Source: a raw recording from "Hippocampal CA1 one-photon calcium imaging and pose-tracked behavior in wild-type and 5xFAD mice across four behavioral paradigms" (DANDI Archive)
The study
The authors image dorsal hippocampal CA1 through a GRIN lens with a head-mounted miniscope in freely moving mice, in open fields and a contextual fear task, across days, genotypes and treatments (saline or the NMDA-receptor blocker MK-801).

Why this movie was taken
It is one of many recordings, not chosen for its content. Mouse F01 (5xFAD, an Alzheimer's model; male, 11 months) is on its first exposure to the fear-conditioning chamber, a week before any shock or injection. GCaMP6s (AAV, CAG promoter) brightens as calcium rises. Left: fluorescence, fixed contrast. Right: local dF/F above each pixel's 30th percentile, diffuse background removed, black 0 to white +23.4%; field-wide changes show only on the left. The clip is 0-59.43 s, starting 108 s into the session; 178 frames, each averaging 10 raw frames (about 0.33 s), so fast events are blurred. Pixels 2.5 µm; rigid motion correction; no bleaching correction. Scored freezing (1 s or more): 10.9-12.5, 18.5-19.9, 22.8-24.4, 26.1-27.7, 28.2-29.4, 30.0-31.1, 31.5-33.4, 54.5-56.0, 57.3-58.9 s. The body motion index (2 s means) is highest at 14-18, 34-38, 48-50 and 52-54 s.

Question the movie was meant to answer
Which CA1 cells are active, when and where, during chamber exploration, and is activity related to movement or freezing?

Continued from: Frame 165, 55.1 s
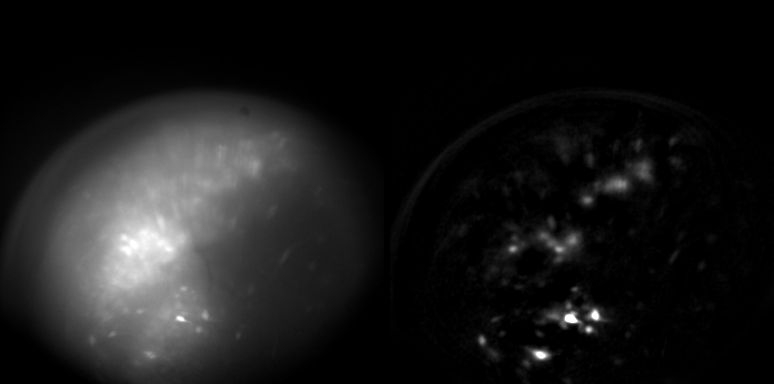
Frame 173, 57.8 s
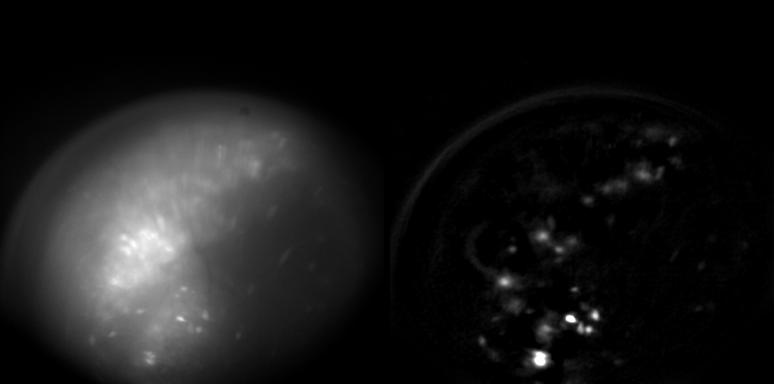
CA1 carries part of one edge-cluster set through the gap between two freezes, then adds new cells as the second begins. The dominant cell looks saturated throughout, but its raw fluorescence peaks at 55.7 s, late in the first freeze, and then falls steadily to 57.8 s, so calcium clearance outweighs any new firing. The inward cell dips by 55.7 s and brightens again at 56.1-56.4 s, just after that freeze ends at 56.0 s. A small body beside the dominant cell switches on in the same frames and then slowly fades. These two start together as the mouse stirs, which hints at a shared trigger, though one coincidence is weak evidence.

A second haloed cell, in mid-field, peaks at 55.4 s, within the first freeze, then decays smoothly over 2 s as calcium is cleared. At the far end, one patch fades while its outer neighbour peaks near 56.7 s, between freezes.

Around the second onset at 57.3 s, a cell between mid-field and the edge goes from faint at 56.7 s to strong by 57.8 s, probably a burst. The outer-edge cell brightens further and a second body appears beside it in raw fluorescence, so a neighbour probably fired. The lens rim strengthens too, and diffuse patches appear nearby, so tissue shift may contribute.

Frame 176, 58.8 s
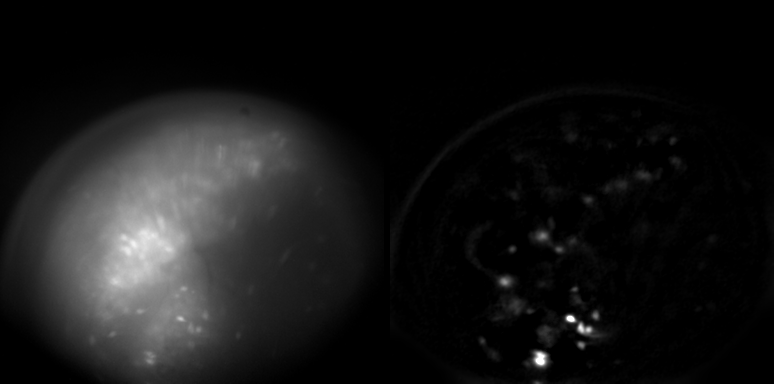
CA1 mostly lets calcium fall during this freeze, while two edge-cluster cells fire late in it. The far-end patch, the mid-field bodies and the cell that burst at 57.8 s all dim gradually, and the inward cell drops to less than half, fitting calcium clearance with little new spiking. The dominant cell still looks saturated, but its raw fluorescence keeps declining behind the clipping. Only the outer-edge pair holds nearly level, so it may still be firing. Field-wide fluorescence falls by about 8% between 57.4 and 58.8 s, as expected if neuropil activity drops with movement, though blood flow or optics could contribute.

Against this decline, a body dark at 58.1 s switches on at 58.4 s and holds. The small body beside the dominant cell, weakening until then, surges at 58.8 s as a curved process appears between it and the neighbour beside it. This is probably a dendrite loaded by backpropagating spikes, but which cell owns it is unclear. The lens rim has weakened and the neighbour stays steady, so a focus shift is an unlikely main cause.

These onsets come more than 1 s into the freeze and differ in time. Ripple-related recruitment is possible but unproven; the freeze neither silences CA1 nor recruits it as a whole.

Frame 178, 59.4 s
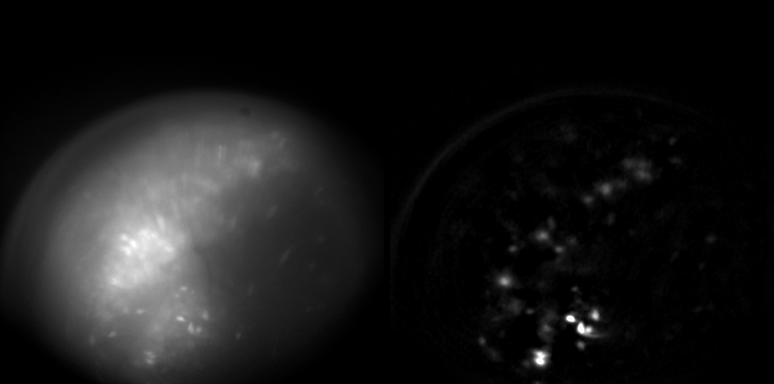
CA1 keeps replacing active cells as the freeze ends at 58.9 s. The small edge-cluster body that surged at 58.8 s saturates by 59.1 s and holds, and stands out more in raw fluorescence, so it probably fired again. The curved process brightens with this body and appears to join it, making it the likelier owner, though the process passes close to the neighbour. By 59.4 s the process dims first, as expected if a thin dendrite clears calcium faster, although a weak signal would also sink into background sooner.

The inward cell, which had been falling through the freeze, turns and climbs at 59.1-59.4 s, as it did soon after several earlier freezes. The outer-edge pair falls slightly, fitting clearance after weaker firing. At the far end, a fading chain reverses into a growing lobed patch, probably several cells with neuropil. The lens rim almost vanishes at 59.1 s and returns by 59.4 s, whereas the patch rises throughout, so motion is an unlikely sole cause. Field-wide fluorescence recovers by about 6% in the same half second.

Some of these changes begin as the freeze ends, but the surging body started before it, so the cells still do not share one onset.

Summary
CA1 pyramidal neurons combine CA3 and entorhinal input under local inhibition. Spikes admit calcium, which GCaMP6s reports with a slow decay. Over this minute, CA1 kept a small, changing set of cells active. An edge group was active at 0 s, and two or three members stayed high past 7 s. A border cell burst once, at 8.7 s. Two cells recurred at fixed places: an inward cell near the edge (7.4, 10.4, 22.2, 45.3, 54.1, 56.4 s, with smaller rises between) and an elongated mid-field cell (0, 2.0, 18, 28.2, 29.9, 31.6, 46.3 s). Cells at opposite ends of the field rose together at 18.5-19.1 s. An edge cell was active through closely spaced freezes at 26-31 s, then faded within one. During vigorous movement, separate groups of neighbours lit up at 14.8 and 37.3 s. Edge-cluster members then carried activity in turn from 41 to 52 s without scored freezing. One cell there reached the largest signal, peaking at 55.7 s, then declined while new cells joined to the end. Beneath these bursts, field-wide fluorescence rose with movement and fell in freezing.

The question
The movie answers this in part. Compact bursts occurred most often in the edge cluster, with others along the border, mid-field and at the far end. As a population they did not follow behaviour: about 24% of burst onsets fell in freezing, which filled 23% of the time, and the area of active tissue did not vary with body motion (r about 0). The freezes did not re-engage one fixed set, and two bouts of strong movement engaged different neighbours. The diffuse signal did follow behaviour: field-wide fluorescence correlated with the logarithm of the motion index (r about 0.6 in 2 s bins, larger than in any time-shifted comparison) and averaged about 6% lower in freezing. Two recurrent cells tended to rise just after freezes ended, a weak lead. The mouse's position is unknown, so place coding cannot be tested here.

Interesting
1. Field-wide fluorescence tracked movement while single-cell bursts did not. The same relation appeared in another 5xFAD mouse and two wild-type mice on first exposure, but not clearly in a third 5xFAD mouse, so it is not specific to the amyloid genotype. Microendoscope background can report summed neuropil activity, as argued for striatum (PMC6338468), but blood flow, motion or focus could also produce it. I am fairly sure of the correlation, unsure of the cause. Co-express a calcium-insensitive fluorophore and test whether the relation survives correction.

2. The elongated cell fired in or beside four successive gaps as freezes ended (28-34 s), and the inward cell rose within about 1 s of seven of nine freeze ends, and usually fell during freezing. Shifting the freezes in time rarely matched this (p about 0.006 each), but these were the two strongest of 57 sites, chosen afterwards, and both also fired at other times. Resumed movement or changed sensory input could drive them. Confidence is low. Follow both cells through the whole session.

3. Edge-cluster neurons carried prolonged activity in turn (0-7, 41-59 s). Place-related firing is possible, although two-photon work in freely moving mice found no local clustering of CA1 place cells (PMC12933062). Amyloid is another: APP/PS1 mice had more hyperactive CA1 cells during running but fewer in quiet wakefulness (PMC9723144). Better focus or expression there could also explain it. I am fairly sure of the recurrence, unsure of the cause. Compare extracted event rates with wild-type mice and with position, then map plaques histologically.

